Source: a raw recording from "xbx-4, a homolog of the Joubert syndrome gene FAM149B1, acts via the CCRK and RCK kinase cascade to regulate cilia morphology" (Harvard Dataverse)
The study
The authors study XBX-4, the worm homolog of the Joubert syndrome protein FAM149B1, in sensory cilia. They film GFP-tagged XBX-4 in amphid, phasmid and AWA cilia of wild-type and dyf-18 mutant worms; DYF-18 is the worm CCRK kinase.

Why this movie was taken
It is one of many recordings made for kymographs and particle velocity measurements. All were deposited, including those filed as not moving or discarded, so movement should not be assumed. This one shows the head of a live dyf-18 mutant, imaged at the amphid cilia. Grey is XBX-4::GFP, expressed from the xbx-4 promoter (inferred from the file name); dendrites and autofluorescence may also appear. Single plane, one channel, full field 512 x 512 px, 0.133 µm per pixel; 225 frames, 0.302 s apart, 0 to 67.7 s, each the mean of 3 raw frames. No stimulus is recorded; age, immobilisation and orientation are unknown. Smoothed, gamma 0.5, bright spots may clip, no bleach correction. The stack was probably motion-aligned, so shifting black edges and whole-image jumps or rotations may be artefacts.

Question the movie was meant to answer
Where is XBX-4::GFP in dyf-18 mutant amphid cilia, and do any particles of it move along them?

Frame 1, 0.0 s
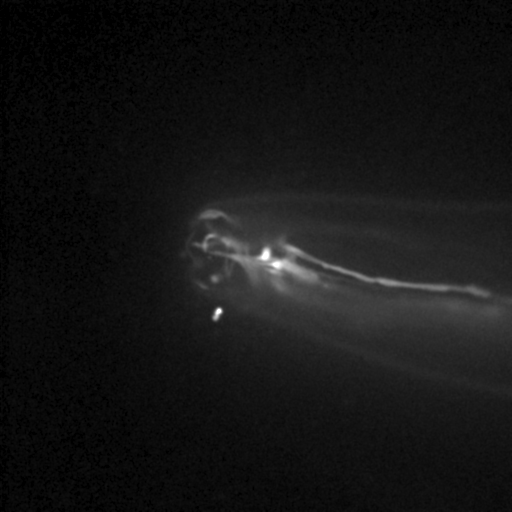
The amphid is a paired head sense organ whose neurons send dendrites forward to the nose, each ending in cilia. Intraflagellar transport (IFT) builds and maintains these cilia: kinesin-II and OSM-3 carry cargo toward the tips, and dynein brings it back. In other work, loss of the kinase DYF-18 (CCRK) or its MAK-family target DYF-5 elongates cilia, and XBX-4 is placed upstream of DYF-18 in several sensory neurons (PMC9391949). XBX-4 is a homolog of FAM149B1, whose loss causes Joubert syndrome. The experiment asks where XBX-4::GFP resides without DYF-18, and whether it travels with IFT or stays put.

The mutant neurons still make the tagged protein, and some of it reaches the anterior end of the head. A long dendrite-like process carries GFP signal toward the nose, so some protein probably fills dendrites. The strongest signal sits in two compact patches about 11 to 13 µm behind the nose tip, a position that fits the ciliary base region or swollen dendrite endings. Fainter strands continue forward, probably cilia, so XBX-4 is apparently not fully excluded from them. The looped outlines at the lips may be other cilia or cuticle autofluorescence, and the isolated bright pair off the bundle has no clear identity. One frame cannot show whether any of this pool moves.

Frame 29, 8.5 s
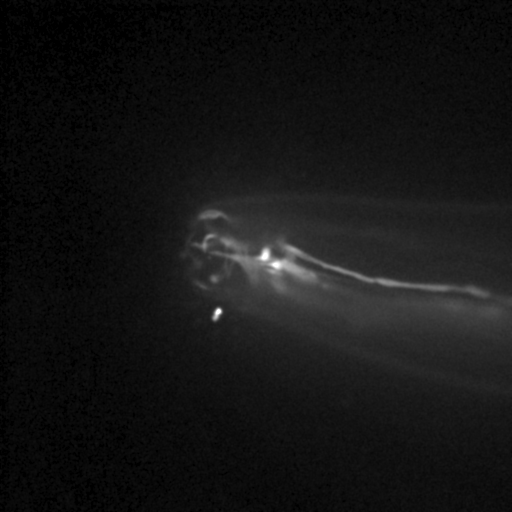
The bulk of XBX-4::GFP stays where it was. The two bright patches near the presumed ciliary bases keep their places and shapes for 8.5 s, and the dendrite-like process keeps its course, so most of the protein at these sites is probably retained there. Rapid exchange of individual molecules could still occur within a patch that looks steady.

In other work, amphid IFT trains move at roughly 0.5 to 1.3 µm/s, so a train could cover about 4 to 11 µm in this interval, much or all of a cilium. No discrete particle can be followed along the forward strands. In the diffuse fan beside them, a faint band of extra signal starts inward at about 0.5 µm/s near 7.9 s, a few percent brighter than its surroundings, which could be an IFT-like packet. The patches lose about 15% of their signal while two small puncta at the lips brighten. Opposite changes at different places point to a small focus change, not loss of protein from the cilia.

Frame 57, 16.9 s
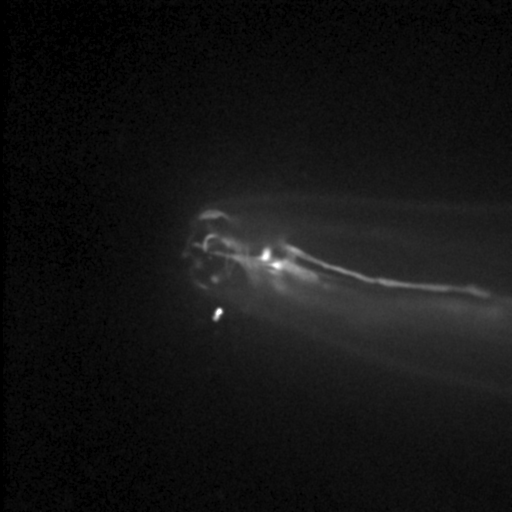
XBX-4::GFP now shows transport as well as standing pools. From about 9 s a faint packet travels toward the nose inside the dendrite-like process, from roughly 22 to 16 µm behind its front end, at about 0.8 µm/s. That is too straight and steady for diffusion and typical of a microtubule motor, so the dendrite probably delivers some XBX-4 toward the cilia in discrete loads. It is only slightly brighter than the process, so most of the protein there is not in visible packets.

In the fan beside the presumed cilia, a weak band continues inward for about 2 to 3 µm at about 0.5 µm/s until near 11 s. Another leaves the patch region rearward from about 11.5 s at a similar speed. These speeds fit IFT, but without knowing where each strand's base and tip lie, anterograde and retrograde cannot be assigned.

The two basal pools stay put, which favours binding, a transition-zone barrier or simply larger endings. All structures shift together by only about 0.1 µm, which is head movement or alignment. The strands and fan dim by about a tenth to a sixth while the lip puncta stay level or brighten, so focus is probably drifting.

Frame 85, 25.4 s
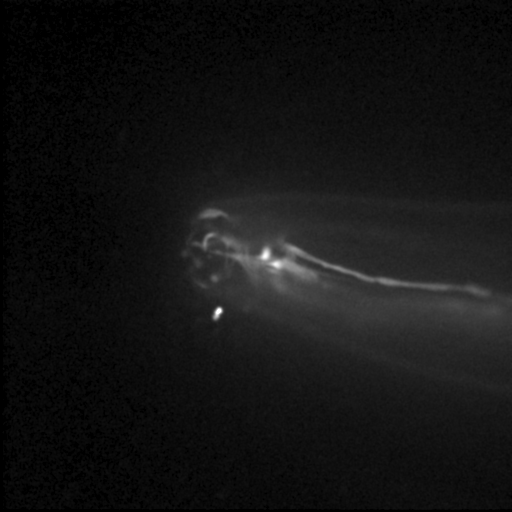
The XBX-4::GFP packet in the dendrite-like process completes its run and stalls. It keeps moving toward the nose at about 0.8 µm/s until about 18.5 s, then reaches a thicker stretch roughly 14 µm behind the front of the process and slows almost to a halt, creeping less than 1 µm by 25 s. The thick stretches themselves do not move, so they are varicosities or changes in calibre, and this one is probably a place where cargo pauses. The packet is not seen to reach a ciliary base.

In the fan beside the presumed cilia, several weak bands pass inward one after another between about 16.6 and 25 s, at roughly 0.4 to 0.9 µm/s. Repeated travel in one direction fits IFT-like transport of XBX-4 without DYF-18. No clear particle can be followed along the forward strands.

Between about 19 and 21 s all structures shift together by about 0.1 µm, which is head movement or alignment. The two basal patches lose another tenth of their signal, as do the strands, while the lip puncta hold or brighten. Slight defocus explains this better than protein leaving the patches.

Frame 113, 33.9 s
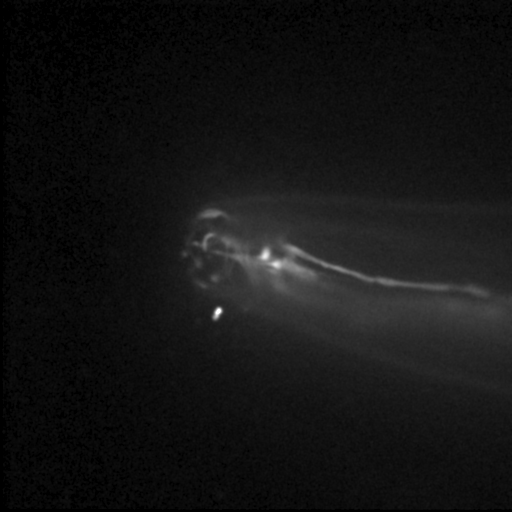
XBX-4::GFP keeps its overall distribution through 33.9 s, with transport continuing faintly beneath the steady pools. Both basal patches, the forward strands and the dendrite-like process hold their places. In the fan beside the presumed cilia, bands start inward near 28 and 32.6 s at about 0.5 µm/s, and weaker ones leave the patch region rearward at a similar speed. The dendritic packet can no longer be followed with confidence after its pause.

The patches lose about a fifth of their signal and the diffuse signal behind them also weakens, while two small puncta at the lips grow clearly brighter. The lips and the amphid endings probably lie at different depths, and focus is passing from one to the other, so the fading does not measure protein leaving the base.

In other work, *dyf-18* and *dyf-5* mutants have elongated cilia, partly through altered IFT (PMC9391949). Directed movement of XBX-4 fits IFT still running here, but the bands could be trains, vesicles or other motor cargo. A labelled IFT protein in the same cilia would separate these possibilities.

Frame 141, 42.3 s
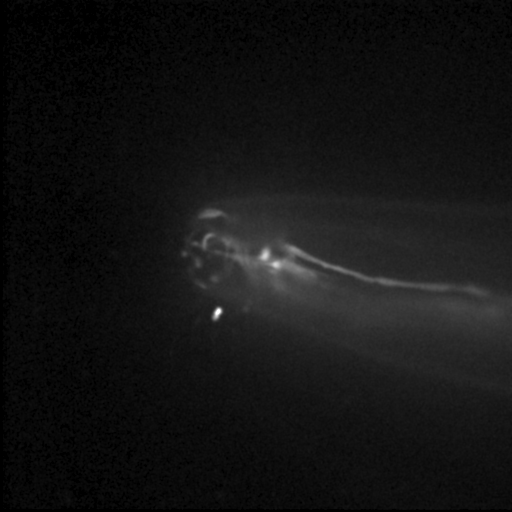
XBX-4::GFP is still held in the same compartments at 42.3 s, while faint packets now show most clearly in a strand running back from the patches. From about 35 s, diagonal trails leave the patch region one after another and travel rearward at about 0.4 to 0.5 µm/s, over as much as 5 to 6 µm. Several similar trails in one direction fit repeated motor-driven loads. If the strand is a dendrite they carry XBX-4 away from the cilia. If it is a cilium bent backward they could instead be heading for its tip, so the motor cannot be named. Trails in the fan become hard to see.

The patches lose about another fifth of their signal and the fan weakens, while the lip puncta and a faint spot off the bundle become clearer. That mixture fits focus drifting away from the amphid endings, so the dimming does not measure loss of XBX-4 from the base.

The steady pools favour retention near the ciliary base, where cargo and motors assemble before entry, with a small mobile fraction. Whether DYF-18 normally changes this balance remains untested here.

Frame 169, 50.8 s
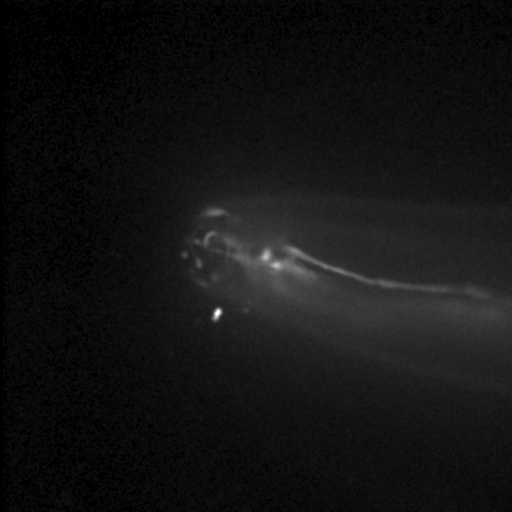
The head tip twitches at the very end of this interval, while XBX-4::GFP stays in the same compartments. Apart from a common shift of about 0.1 µm at 43 to 46 s, everything holds still until about 50.5 s. Within the next 0.3 to 0.6 s the lip arc and nose loop move back and about 0.2 µm to one side. The dendrite-like process behind moves a similar distance to the other side, and the basal patches shift by under 0.1 µm. Puncta at the lips, close to the arc but probably at another depth, do not follow it. Neighbours moving differently cannot come from shifting or rotating the whole image, so the tissue itself deformed, probably through a brief contraction of head or pharyngeal muscle. The patches, loop and process also dim with the movement, as parts tilt out of focus.

Until then, faint packets keep leaving the patch region rearward along the strand behind it, at about 0.5 µm/s. The twitch interrupts these trails. Between 42.3 s and the twitch the patches fade gradually with the continuing focus drift, which is not evidence that XBX-4 left the cilium.

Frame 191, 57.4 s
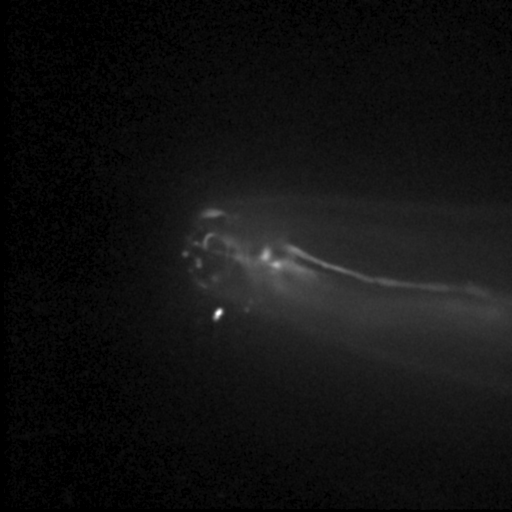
The head tip relaxes, and XBX-4::GFP keeps the same distribution through 57.4 s. The lip arc, nose loop and dendrite-like process start back at about 51.1 s, and by 52.0 s they lie within about 0.06 µm of where they were before the twitch. A deformation that appears and undoes itself in roughly 1.5 s fits a brief muscle contraction, and nothing else moves by a comparable amount up to 57.4 s. The signal lost during the twitch largely recovers with it, so that dip was a change in focus.

The patches then fade slowly again while the lip puncta stay bright, consistent with the amphid bundle lying away from best focus. Weak trails may still run rearward from the patches, but in this dim view they are near the detection limit, so their absence would not mean that transport stopped.

The twitch left no visible redistribution of protein. Retention at the patches remains the best reading for most of the XBX-4, with a small moving fraction.

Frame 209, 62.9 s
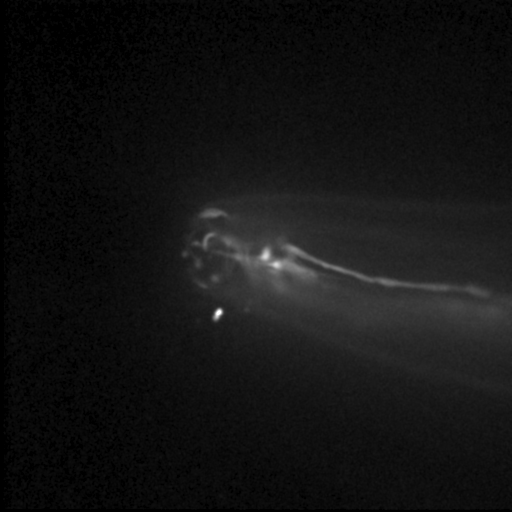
XBX-4::GFP stays in its usual compartments until about 62.0 s. Within the next second the basal patches, the forward strands and the dendrite-like process all become brighter and sharper together, without changing position. Motors at about 1 µm/s could not fill roughly 10 µm of strand in that time, and new synthesis is far slower. At the same moment the faint spot off the bundle and some puncta at the lips weaken, so the head probably shifted in depth and brought the amphid bundle into better focus.

The recovery shows that most of the earlier dimming at the patches and strands came from focus. A thin strand can now be traced from the patches almost to the nose loop. If it is a cilium, XBX-4 extends along much of its length at a lower level than near the base. No particle can be followed along it, and this clearer view is too brief to test for faint IFT cargo.

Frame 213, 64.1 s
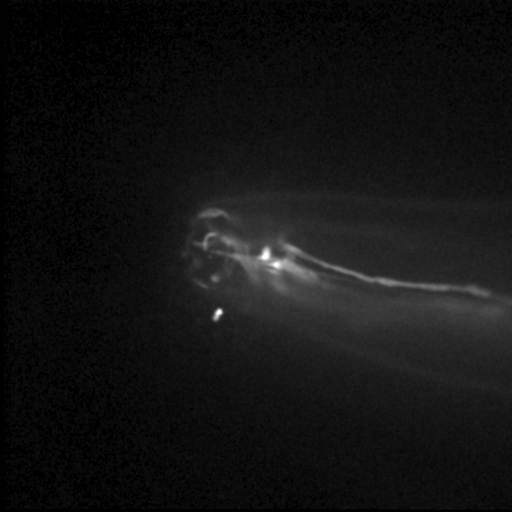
More of the existing XBX-4::GFP comes into focus, and no redistribution is visible. From 62.9 to 64.1 s the bundle sharpens steadily without changing position. The diffuse fan beside the presumed cilia resolves into several strands, a short streak appears alongside the rear basal patch, and a faint second process emerges behind that patch, roughly parallel to the first. These structures appear along their length at once, with no front advancing from base or dendrite, while the faint spot off the bundle disappears. The head has therefore probably kept shifting in depth.

This corrects my simple picture of two patches with a blurred fan: the fan probably includes several ciliary or dendritic segments. An amphid contains twelve sensory neurons, so multiple endings at different depths are expected. If the second process is a dendrite, its approach to the rear patch supports placing that pool near a dendrite ending or ciliary base. No particle can be followed along the clearer strands, but 1.2 s is too short to rule out slow or infrequent transport.

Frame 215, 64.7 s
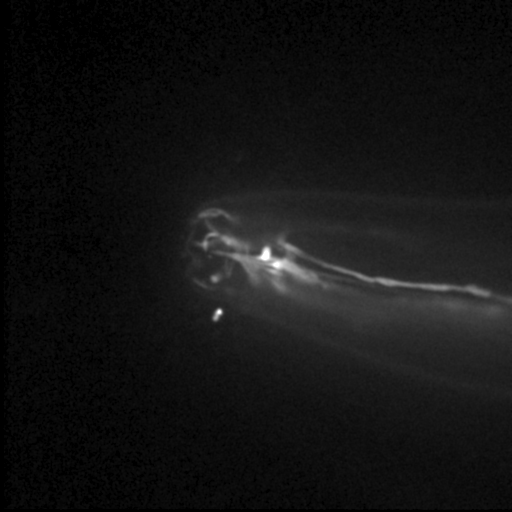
The head probably keeps shifting in depth, bringing more neuronal endings into view without visibly moving XBX-4::GFP within them. Over 0.6 s, strands in the fan beside the basal patches separate further. Thin processes running back from the rear patch sharpen, and a strand linking the lip arc to the nose loop emerges. Meanwhile the front of the original dendrite-like process weakens by about a quarter. This mixed gain and loss fits a changing focal plane better than delivery of new protein.

A small spot stands out at the back of the broad signal behind the rear patch by 64.4 s, then stays in place to 64.7 s. A spot was already faintly visible at the same place at 0 s and faded along with the bundle, so it is probably a fixed part of a neurite coming back into focus, not newly arrived cargo.

The thin processes strengthen the idea that several dendrites converge on this region. The "basal patches" may therefore combine endings from more than one neuron, and their brightness cannot be assigned to a single cilium.

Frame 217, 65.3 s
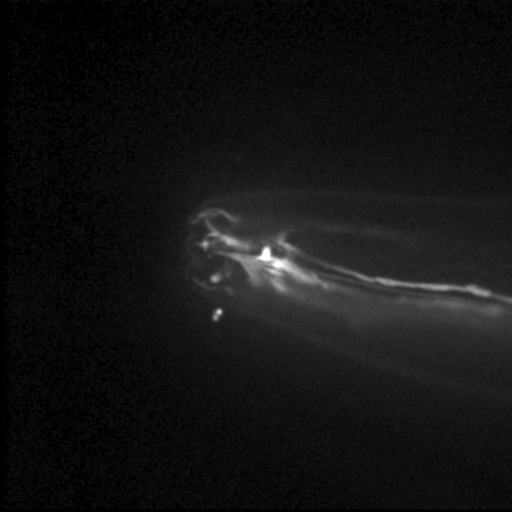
The amphid endings are probably still moving through the focal plane, with XBX-4::GFP staying put inside them. Over 0.6 s the front of the original dendrite-like process dims by about a fifth while its rear stretch brightens by about 40%, so this process probably slopes in depth, its front leaving focus as its rear enters. At the same time the broad signal behind the rear patch brightens, the strand behind the nose loop strengthens as the front of the loop fades, and a faint process appears on the far side of the original one. Losses and gains this close together, along whole lengths and without an advancing front, do not look like transport.

The small spot behind the rear patch keeps its place as it brightens, as expected for a fixed part of a neurite. The isolated pair loses about a third of its signal and separates into two bodies without moving. It fades as the amphid comes into focus, so it probably lies at another depth, and its earlier steady brightness probably owed something to clipping.

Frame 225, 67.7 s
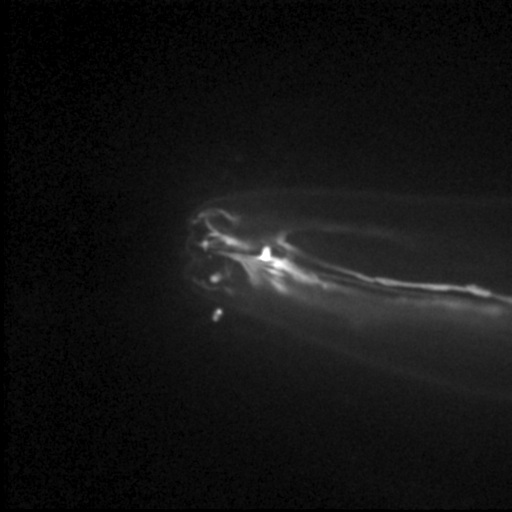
XBX-4::GFP stays in place to the end of the recording, and the drift in depth has nearly stopped. Over 2.4 s the patches, strands and processes keep their positions. The fan strands sharpen slightly and the rear of the original dendrite-like process brightens by about a tenth, while its front holds steady and the isolated pair dims further, so a small focus change probably continues.

The small spot behind the rear patch has now held still for about 3.3 s, again as expected for a fixed part of a neurite.

Across 67.7 s, this *dyf-18* mutant keeps XBX-4 strongest near the presumed ciliary bases and dendrite endings, with less along probable cilia. A small fraction moved. One packet travelled toward the nose in the dendrite-like process from about 9 to 18.5 s and then stalled, and repeated faint trails ran at about 0.5 µm/s in the fan and in a strand behind the patches. Anchoring, a local barrier or larger endings could maintain the pools around this traffic. Overlapping endings leave the moving strands unidentified and, without wild type, DYF-18's contribution remains open.

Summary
Amphid neurons send dendrites to the nose, where each ends in cilia built and maintained by IFT. In this *dyf-18* mutant, XBX-4::GFP is strongest in two patches about 11 to 13 µm behind the nose tip, probably ciliary bases or swollen dendrite endings. It is weaker in dendrite-like processes and in strands running forward, probably cilia. These pools stay put, but a small fraction moves. A faint packet travels toward the nose in the dendrite-like process at about 0.8 µm/s from about 9 to 18.5 s, then stalls at a thick stretch. Repeated trails run inward in the fan and rearward from the patches, mostly at about 0.4 to 0.6 µm/s. The amphid signal fades until about 62 s while lip puncta brighten, so focus is drifting. A brief twitch deforms the head tip at 50.5 s and relaxes by 52.0 s. From 62 s the bundle refocuses, and by 65.3 s the patches are brighter than at 0 s, so bleaching was modest. Binding at the base, a transition-zone barrier or larger endings could keep the pools steady.

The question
The movie answers partly. XBX-4::GFP location is fairly clear: 0, 64.1 and especially 67.7 s show strong signal near presumed bases, some in dendrite-like processes and less in probable cilia. Without a ciliary or transition-zone marker, these compartments remain inferred. Some XBX-4 does move. The dendritic packet and the trails in the fan (about 8 to 35 s) and behind the patches (about 11 to 50 s) mostly run one way at motor-like speeds, and a matching stretch of tissue shows no such bias. They are only a few percent brighter than the strands, so they are easily missed by eye. Which are cilia, and which end is the base, is not settled, so the motion is IFT-like and not proven IFT. No clear particle was found along the forward strands. Without wild type, the movie cannot show what losing DYF-18 changes.

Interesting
1. Trails in the strand behind the patches run rearward, away from the presumed bases, most clearly from 35 to 50 s. This could be return traffic into a dendrite or movement toward the tip of a cilium bent backward. Confidence: high for directed motion, low for its identity. Test with a transition-zone marker and a labelled IFT protein in the same neuron.

2. Several strands splay from the bundle beside the patches (67.7 s). They could be wing-neuron cilia, such as AWC, or dendrite endings at other depths, so XBX-4 may occupy different cilia types. Confidence: high for several strands, low for identity. Test with cell-specific markers and z-stacks.

3. The dendritic packet stalls at a fixed thick stretch at about 18.5 s, long before the cilia. Dendritic varicosities may be pausing sites for XBX-4 cargo. Confidence: high for the run, moderate for the stall and low for its meaning, since it is one event. Test with faster, brighter imaging of single labelled dendrites in both genotypes.

